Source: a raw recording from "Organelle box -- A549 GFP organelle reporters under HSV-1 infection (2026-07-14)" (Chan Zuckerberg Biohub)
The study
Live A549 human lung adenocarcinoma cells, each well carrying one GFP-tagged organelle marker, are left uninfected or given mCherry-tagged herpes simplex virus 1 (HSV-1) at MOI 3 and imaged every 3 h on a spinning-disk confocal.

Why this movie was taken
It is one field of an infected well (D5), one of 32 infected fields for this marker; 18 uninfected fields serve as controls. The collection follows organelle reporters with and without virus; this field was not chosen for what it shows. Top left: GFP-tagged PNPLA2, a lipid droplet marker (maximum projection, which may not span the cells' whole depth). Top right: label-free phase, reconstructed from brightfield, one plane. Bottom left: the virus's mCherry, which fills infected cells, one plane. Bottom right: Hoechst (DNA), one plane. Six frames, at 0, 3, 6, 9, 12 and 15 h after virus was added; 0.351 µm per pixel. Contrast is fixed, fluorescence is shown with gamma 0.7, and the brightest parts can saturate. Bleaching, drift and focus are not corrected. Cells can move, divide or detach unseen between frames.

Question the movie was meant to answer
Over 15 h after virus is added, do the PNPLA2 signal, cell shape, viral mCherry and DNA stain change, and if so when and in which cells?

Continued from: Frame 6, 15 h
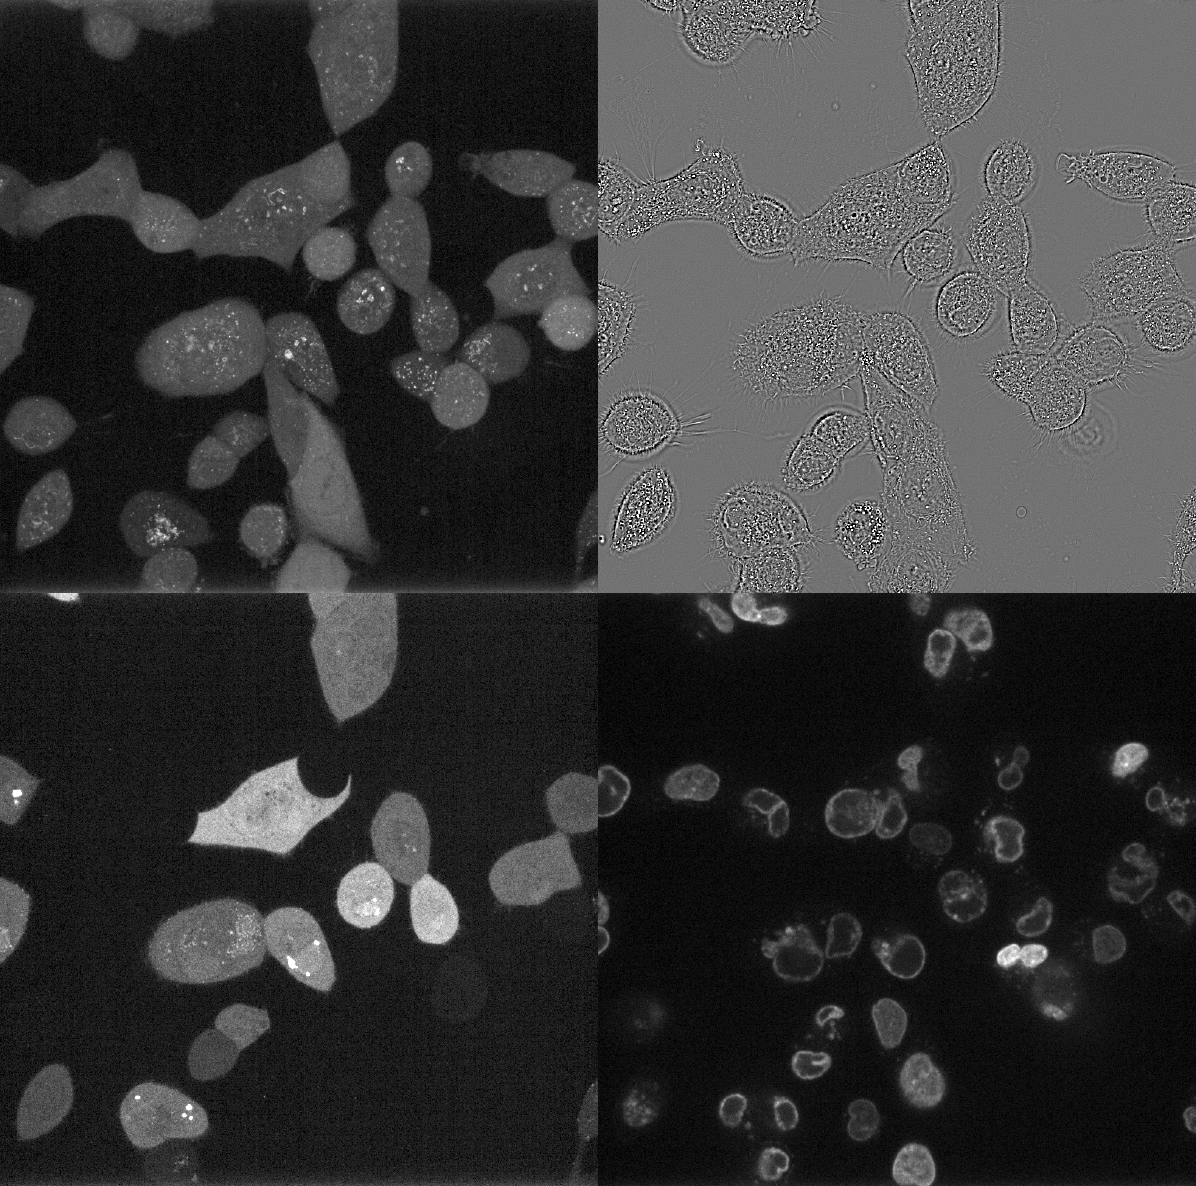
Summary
A549 cells store triglyceride in droplets that PNPLA2 helps break down. HSV-1 replicates in their nuclei and, from other work, displaces host chromatin (PMC6832731) and loosens cell adhesion. At 0 h the cells formed a joined, spread sheet covering about 75% of the field. By 3 h some had contracted while mCherry was at or barely above background; cover fell to 59% at 6 h, 43% at 9 h and 35% at 15 h. One cell was clearly mCherry-positive at 6 h, six at 9 h, about seventeen at 12 h and eighteen at 15 h. Differences in genome dose and in how readily each cell permits viral transcription probably cause this stagger. Nuclei changed from textured ovals to DNA rims around dim interiors, convincingly from 9 h, probably as replication compartments expanded; in one round cell the rim appeared with mCherry still at background. By 15 h one rim had become beaded, a possible sign of late chromatin collapse. Two pairs of neighbours probably fused, by 9 h and by 15 h. One mCherry-dark cell blebbed and condensed its DNA from 6 h. Some cells stayed mCherry-dark, and two in the lower centre also stayed spread, so they may have escaped or delayed infection.

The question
The movie answers it partly. Viral mCherry clearly rises, in single cells from 6 h and widely by 12–15 h. DNA clearly changes, to rims in many positive cells and at least one dark one (9, 12 and 15 h). Cell shape changes from 3 h; mCherry-dark cells also retract and a strongly positive cell stays flat at 15 h, so shape does not simply follow reporter level. Two uninfected fields gained cover over the same hours (47 to 65% and 38 to 53%), while an infected field in another well lost it (63 to 29%), so the retraction goes with infection rather than imaging. PNPLA2 changes without a consistent link to mCherry: coarse strands appear at 12 h, puncta thin by about a third and haze dims by about a fifth over 15 h. Uninfected fields lose about 40% of their puncta density, and their haze dims too, so those overall declines cannot be credited to the virus.

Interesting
1. PNPLA2 formed coarse strands, some curled around nuclei, at 12 h, and most had changed to puncta or haze by 15 h. They could be aligned droplets or PNPLA2 on ER or another membrane. The strands are clear; a viral cause is uncertain, since dark cells have them too and uninfected cells show finer curved arrays. Droplet dye, an ER marker and faster imaging would test this.

2. Large mCherry foci enlarged within or on the DNA rims in some cells (9–12 h), but not in the first positive cell, even with its nucleus in plane, nor in the bright flat cell. Reporter level alone therefore does not explain them. They do not coincide with PNPLA2 puncta. Nuclear viral assemblies are moderately likely. Z-stacks with ICP8 and capsid staining could identify them.

3. Two probable fusions. Neighbours separated by a 1.6-fold step in PNPLA2 haze at 6 h had level haze around both nuclei at 9 h; that cell then filled evenly with mCherry, tripled it between 12 and 15 h and stayed flat. A wide positive cell and its bright-haze, mCherry-dark neighbour likewise levelled both signals by 15 h. Mixing of cytoplasm is likely; viral glycoproteins are the plausible but untested cause. Membrane labelling, minute-scale imaging and gB-deficient virus would test it.

